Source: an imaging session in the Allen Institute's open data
# An echo in the grey gap: inhibitory cells of the visual cortex in a mouse still in training

A picture flashes for a quarter of a second and the screen turns grey. About 270 ms later, with nothing to see, a scattered set of inhibitory neurons in this mouse's primary visual cortex sometimes bursts together. The echo is uncommon while the animal runs and largest while it stands, either resting quietly or drinking. A stop to drink turns four in five inhibitory cells down, so the echo then rises out of an unusually quiet inhibitory network.

The same hour held two other surprises. The mouse almost never reported one of its eight pictures, although its inhibitory cells responded to that picture in full. And eight cells switched on for a minute or two at a time when the animal lapsed into fruitless licking.

## The circuit and the task

Cortical inhibition is divided among several families. From other work, parvalbumin (PV) cells restrain the cell bodies of excitatory neurons and somatostatin (SST) cells restrain their dendrites. VIP cells mainly inhibit SST cells, and neurogliaform cells spread slow inhibition through the top layer. Here all families carried the calcium indicator jGCaMP8s, with no label to tell them apart. Every family name below is therefore a guess from depth and behaviour.

The recording followed 488 cells in eight planes, 39 to 312 µm below the surface, about 11 times a second. Activity is given as fluorescence above a cell's baseline (% ΔF/F), and differences as percentage points.

The mouse, a male of four and a half months, was in a training stage of a change-detection task. One of eight natural pictures, here called A to H, flashed for 250 ms every 750 ms. Licking when the picture changed earned water, and licking early postponed the change. The mouse reported 146 of 250 changes and licked on 3 of 36 sham changes. It ran for 72% of the hour and usually stopped to drink.

Shared fluctuations sort the cells into loose groups:

- **Picture cells** (48) respond strongly to each flash and tire only modestly. They resemble SST cells.
- **Ramping cells** (110) lie mostly in the upper 160 µm. In 89 of them activity climbs during the gap before the next flash, as VIP cells are known to do with familiar pictures (Garrett et al., 2020, eLife).
- **Running cells** (135) have larger bodies and lie mostly at 196 to 274 µm. They average 29% during running and 3% at rest, and may include many PV cells.

Two small, tight ensembles of 20 and 8 cells are described below. The other 167 cells are mixed.

## 1. One cell in seven echoes the flash

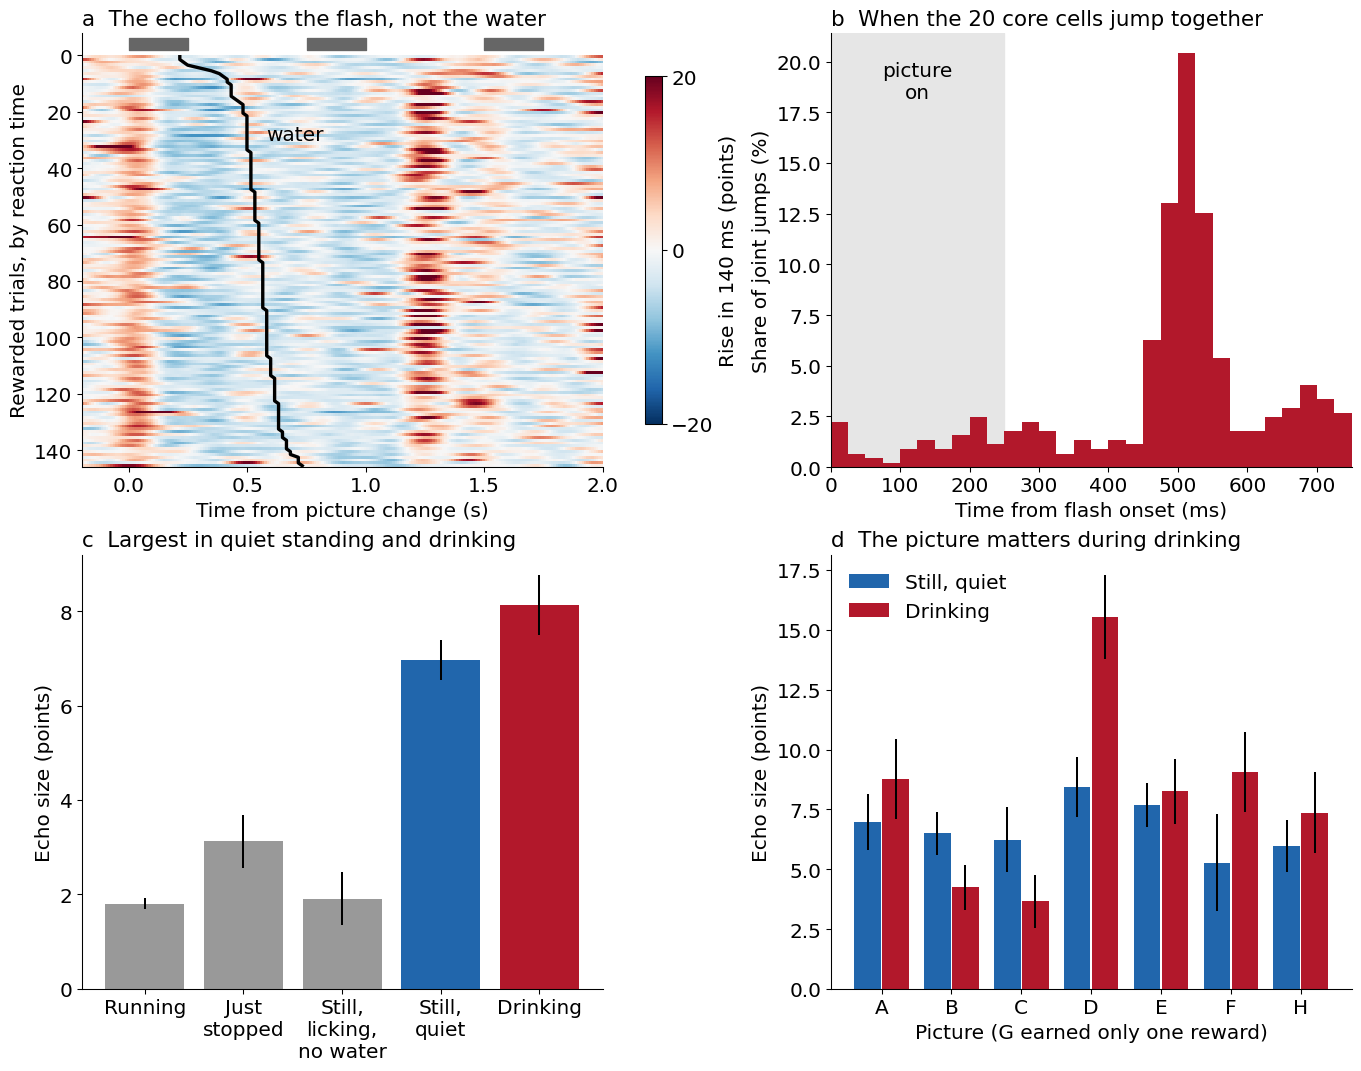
After a rewarded change, the new picture flashes a second time while the mouse drinks. In the gap that follows, 67 cells (14%) jump abruptly, by 8 points on average (panel a, where grey bars mark flashes). Cells picked on half the trials give 7.5 points on the other half. The jump restores about two thirds of the activity these cells lost as the mouse stopped. The echoing cells are layered. They make up 30% of the cells at 39 to 78 µm, 2% at 196 to 235 µm and 14% at 274 to 312 µm. Picture cells and running cells take almost no part.

The echo keeps the time of the screen. On the 50 trials where it exceeded 10 points, its steepest rise, estimated between frames, came 520 ms after flash onset, and half of those trials fell between 506 and 534 ms. Later water did not delay it: the echo shifted by 1 ± 7 ms per 100 ms of reward delay. It also ignored the rhythm of the tongue. Raw fluorescence rose 3.7% in these cell bodies and only 0.5% in the surrounding mesh of fibres, the neuropil, so stray light from that mesh cannot explain it.

At the heart of the echo is an ensemble of 20 core cells, 19 of them within 120 µm of the surface. Their pairwise correlation over the hour is 0.56, against 0.15 for inhibitory cells in general, and it is still 0.52 for pairs more than 200 µm apart. They made 521 large joint jumps. Of these, 52% fell in a 100 ms window around the echo time, which covers 13% of the flash cycle (panel b). Pairing the cells across different flashes abolished such jumps. The cells thus echo together, by an amount that varies widely from flash to flash.

One possible mechanism is a rebound. Familiar stimuli are known to set off a time-locked oscillation near 5 Hz in mouse visual cortex, which is larger in immobile animals (Gao et al., 2021, Journal of Neuroscience, and work discussed there). A burst 270 ms after the picture vanishes could be one beat of a similar rhythm, arising in the cortex or relayed by the thalamus. This session cannot show that it is a rhythm, because the next flash arrives just when a second beat would be due. A slow visual response to the picture's disappearance remains possible.

## 2. Stillness favours the echo, with or without water

The echo averages 1.8 points during running and 3.1 just after an unrewarded stop. It reaches 7.0 when the mouse stands quietly, far from any reward, close to the 8.1 seen during drinking (panel c above). A still wheel is not enough, because standing and licking for nothing gives only 1.9. The core cells, which were grouped without reference to reward, show the same pattern. Running makes large echoes rare without abolishing them: they follow 9% of flashes, against 32% in quiet standing.

Water is therefore not needed, but the echo comes sooner after a rewarded change. One second after a stop to drink it is already at full size. One second after a stop without licks it is about 4 points, and it takes a few seconds more to grow.

The picture can matter too. During drinking, picture D gave an echo of 16 points, while B and C gave about 4 (panel d). A pure reward or movement signal would not care which picture had just been shown. D also gave the largest echo during running, but in quiet standing all pictures gave much the same, 5 to 8 points.

The core cells also run against the crowd on slower scales. All 20 are more active in quiet rest than during running, averaging 75% against 26%, while the population as a whole halves at rest. Two long pauses late in the hour weigh heavily here, and other rests gave about 50%. Stillness is not their only drive. When the flashes ended for good, they leapt from 17% to 139% with the mouse still running, while the ramping cells doubled and the picture cells fell silent. That happened only once.

Work that matched activity to gene expression found superficial types that prefer rest, including a putative layer 1 VIP type and one kind of neurogliaform cell (Bugeon et al., 2022, Nature). Either is a candidate. My guess is that the picture cells normally hold this ensemble down, and that a stop weakens their grip enough for a rebound to get through. Release alone cannot be the whole story: on the grey screen before the task, the picture cells were also silent and the core cells stood at just 33%.

## 3. Reward quietens inhibition, mostly because the mouse stops

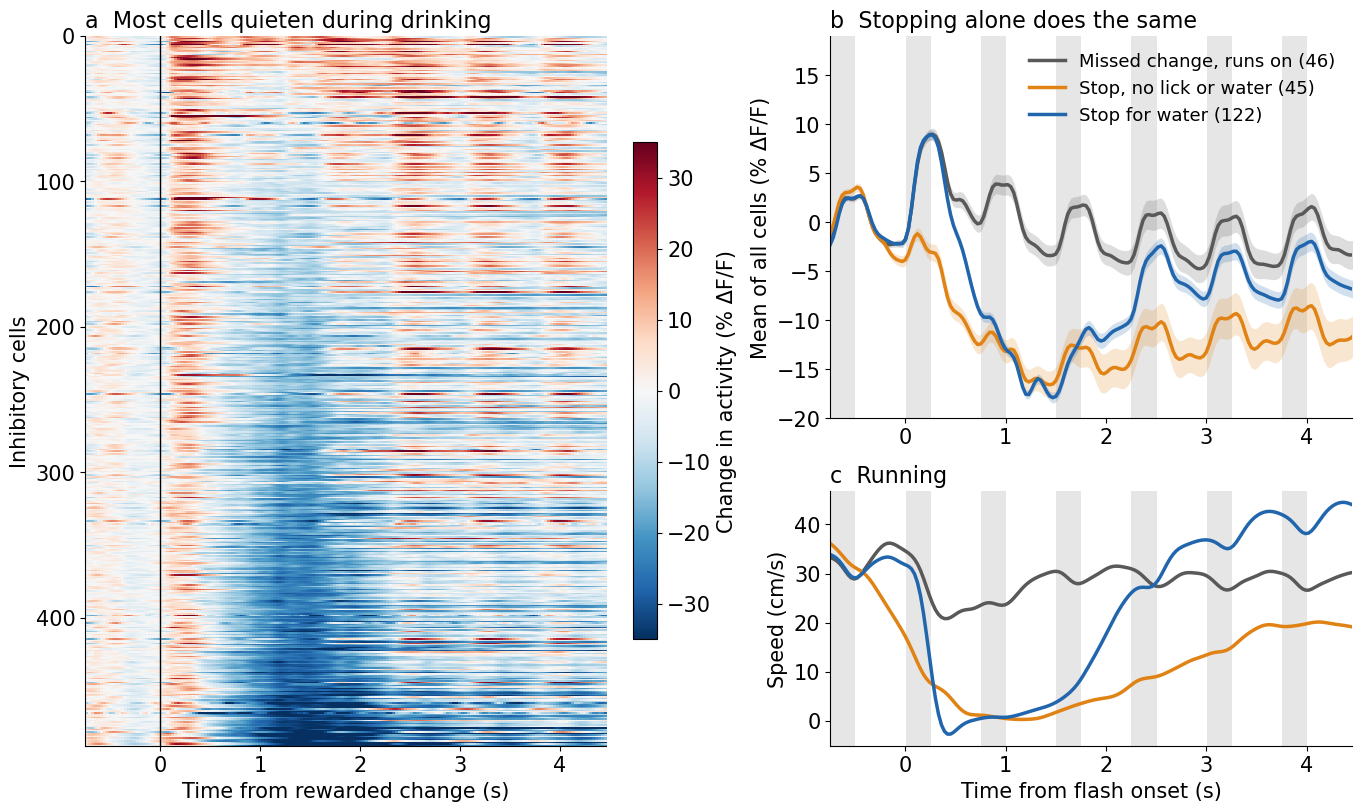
Between 1 and 1.75 s after a rewarded change, 394 cells (81%) are less active than before it and only 24 are more active (panel a). Mean activity falls from 24% to 11%. All but two of the running cells take part. The neuropil dims too, but 363 cells still fall when all of it is subtracted.

The fall needs no water (panels b and c). Stops for reward lowered the population by 15 points. Spontaneous stops from a similar speed, without licks, lowered it by 14 and affected largely the same cells (correlation 0.74). Missed changes through which the mouse kept running left the level unchanged. The 12 rewards taken from near standstill were followed by a rise of 5 points, much as missed changes from standstill were. On held-out stretches of the session, running explained more than 2% of the variance in 451 cells, and reward added that much in almost none.

One result does not fit speed alone. Stops accompanied by unrewarded licks lowered activity by only 6 points, so the kind of stop matters as well. The probable cause of the fall is a quick withdrawal of the arousal-related and motor input that accompanies locomotion, though a small shift of focus on stopping could contribute.

Reward is known to excite most VIP cells across the cortex early in the learning of an auditory task (Szadai et al., 2022, eLife). Here 103 of the 110 VIP-like ramping cells fell and one rose. The loss of running drive could hide a reward signal, but none appeared in these cells after the few rewards taken from standstill either.

## 4. A new picture doubles the response, for one flash

Of the 488 cells, 403 rise with an ordinary repeated flash. A change lifts the mean response from 3.7 to 8.7 points, with 295 cells responding more and 14 less.

The extra response is spent at once. Around 75 missed changes with no licking to disturb them, the last old flash and the first three new ones gave 3.3, 7.9, 2.2 and 3.4 points. Picture cells adapt more gently, giving 10.8, 14.9, 13.7 and 10.9. A shallow decline then continues in the running mouse, from 4.3 points in early repeats to 3.4 after twenty or more.

Older history leaves little mark. Neither the number of preceding repeats nor a reward at the previous change measurably altered the population's response to a change. This fits fast, picture-specific adaptation in the excitatory inputs, which a few flashes saturate and a new picture bypasses. It requires no expectation that builds with waiting.

## 5. The cortex registers a picture that the mouse will not report

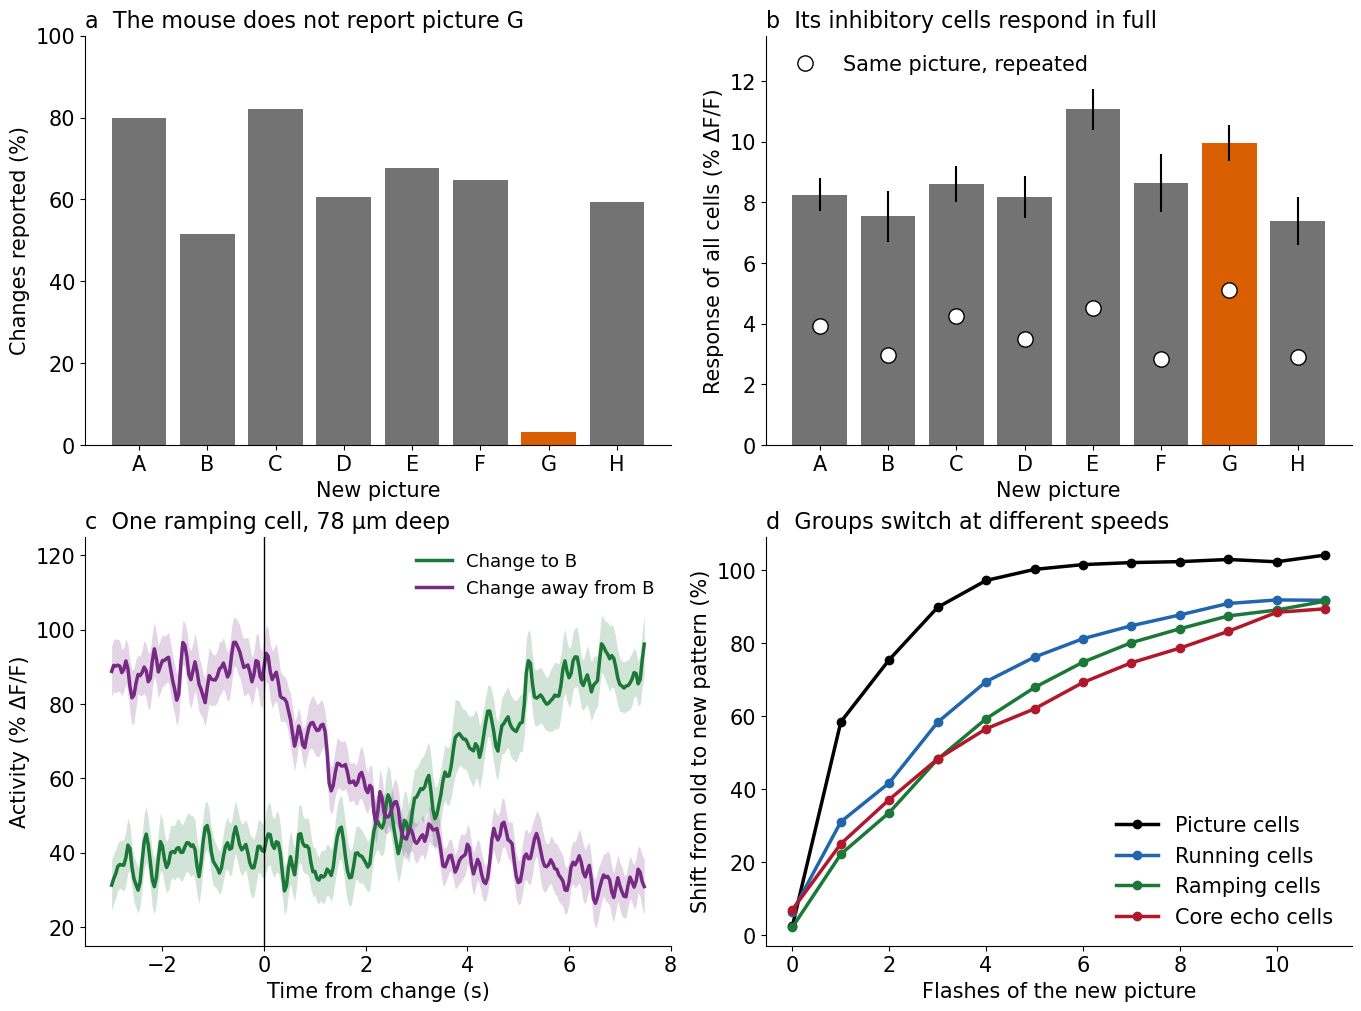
The mouse reported only 1 of 31 changes to picture G, against 145 of 219 changes to the other seven (panel a). Changes away from G were reported normally, at 65%, so the animal could tell G from the rest.

The inhibitory cells show no matching deficit (panel b). Changes to G evoked 10.0 points, against 8.5 for the others. The pattern across cells identified G on all 31 held-out occasions. It also marked 27 of them as changes, while mistaking 3% of repeated flashes for changes. Some of that signal is specific to G: a readout that had never met G caught only 16. But the same test caught only 15 of 30 changes to picture A, which the mouse reported 80% of the time.

The legs noticed as well. On 21 of 24 missed changes to G during running, the mouse slowed. The average loss was 15 cm/s, against 3 cm/s for an ordinary repeat. More generally, reported and missed changes evoked similar responses, 9.1 and 8.1 points, with no reliable difference once picture and running were allowed for.

The failure therefore probably lies after this circuit, in the link from seeing to licking. A mouse in training may have learned which pictures are worth a lick without learning the general rule. Excitatory cells were not recorded, so a weakness in their output is not excluded.

## 6. Each picture sets a pattern that lasts through the gap

The cells do not return to a common level between flashes. In the last 200 ms of the gap, the activity of 477 cells still depends on which picture is being repeated, even with running taken into account. Picture identity explains a median 30% of the variation between series of repeats, against 3% by chance. The ramping cells alone identify the picture in 92% of held-out gaps, where guessing would give 12.5%.

Some of this is calcium left over from the flash. But spiking estimated from the traces still identifies the picture in 73% of gaps using all cells, and in about half using the ramping cells, which suggests real firing there.

Some preferences are widely shared. Picture B produces the highest level in 75 of the 135 running cells, and H the lowest in 93. Cells that pool the same broad local excitation would behave this way.

The groups' fluorescence changes pattern at very different speeds (panels c and d above). Picture cells move 58% of the way to the new pattern after one flash and 90% after three. Ramping cells move 22% after one and 48% after three, and need seven flashes, about five seconds, to reach 80%. The cell in panel c barely ripples with single flashes, yet roughly doubles its level over six seconds of picture B. The lag is much the same after misses, so drinking does not cause it.

Much of that lag may be slow calcium clearance. In estimated spiking, the ramping cells move about 60% of the way after one flash and pass 80% by the third. Their calcium carries the last picture for seconds, but that does not show that their firing holds a memory of it.

## 7. Eight cells mark spells of fruitless licking

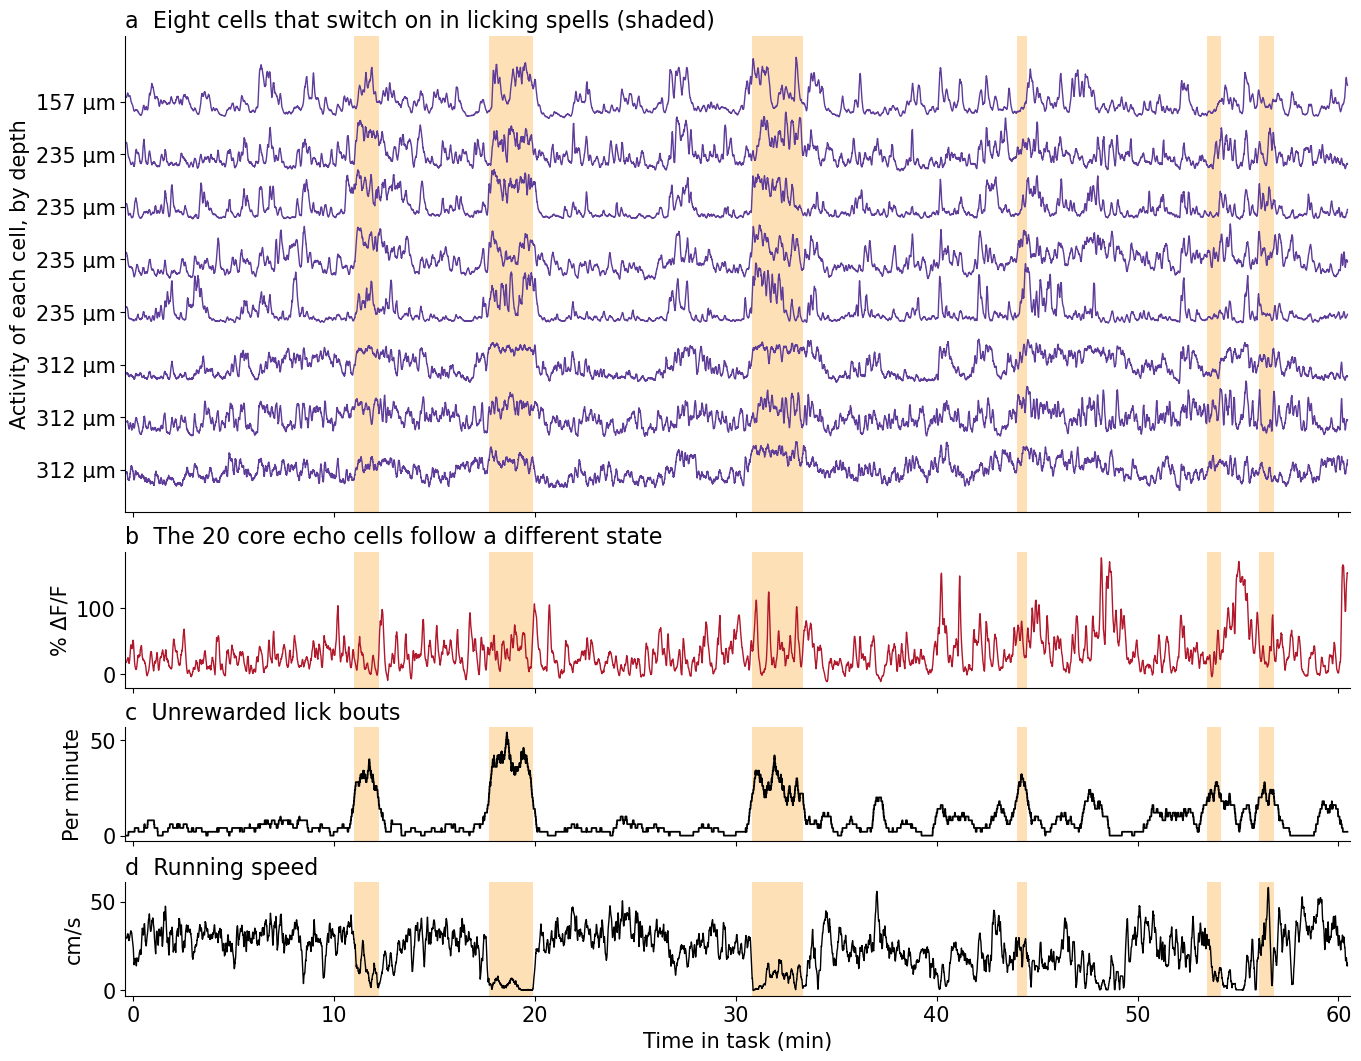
Six times the mouse fell into a spell of premature licking, lasting 32 to 154 s. Unrewarded lick bouts rose from 6 to 30 a minute, running usually slowed, and rewards nearly ceased. Eight cells rose from 35% to 91% in these spells, more for their usual range than any others (panel a). Seven lie at 235 or 312 µm, and no two are closer than 85 µm across the field. Of the eight cells that rose most in the first two spells, six ranked among the top 13 in the later four.

These cells do not simply follow the tongue or the legs. In the lick-free moments of brisk running within spells, about 20 s in all, they stood at 77%, against 33% at such speeds elsewhere. Nor do they merely count repeats, which pile up during a spell: within ten flashes of a change the figures were 79% and 34%. Their raw fluorescence rose 23% while their surroundings dimmed by 1%.

They also separate two kinds of inactivity. During a quiet rest near minute 55, the eight stayed at 28% while the core echo cells reached 128% (panel b). During licking spells the core cells were no more active than usual. Slow running can thus go with quite different inhibitory states.

The link to licking is imperfect. The eight responded weakly or not at all in the last two spells, and nearly half of their most active time fell outside spells. Near minute 27, for example, they switched on for a minute of slower running with almost no premature licks. They probably follow an internal state that often produces such licking, perhaps through a neuromodulator for which they carry receptors. A shared change of posture or gaze is another possibility.

## 8. Over the hour the background rises and the flash response shrinks a little

The mouse reported 76% of changes in the first third of the session and 37% in the last. Inhibition did not fade with its performance. At matched running speed, the running cells climbed from 18% in the first quarter to 38% in the last. Nearly all rose, though this shared drift is part of what groups them. Meanwhile the population's response to a repeated flash shrank from 4.4 to 3.9 points, for the same mix of pictures. Picture cells shared the decline, from 11.7 to 10.0.

A growing background of inhibition could accompany satiety and waning engagement, but this is the least secure finding. The focal planes moved by 3 µm at most, and the running cells brightened by 17% in raw fluorescence against 6% for their neuropil. However, other cells in the same planes brightened by 8 to 14%. Much of the rise may be optical, or a slow build-up of calcium under the laser.

## What this session suggests

In this one mouse, inhibition behaves as several systems with different clocks. A large majority follows locomotion within a second and flags a new picture for a single flash. Activity between flashes still reflects which picture is being shown. Two small ensembles go their own way, one timed to tens of milliseconds after a flash and the other to behavioural spells lasting up to a few minutes. Averaging all inhibitory cells together would nearly erase both. Their tight coordination could reflect distinct molecular types or simply shared input, which staining these same cells could help to decide.

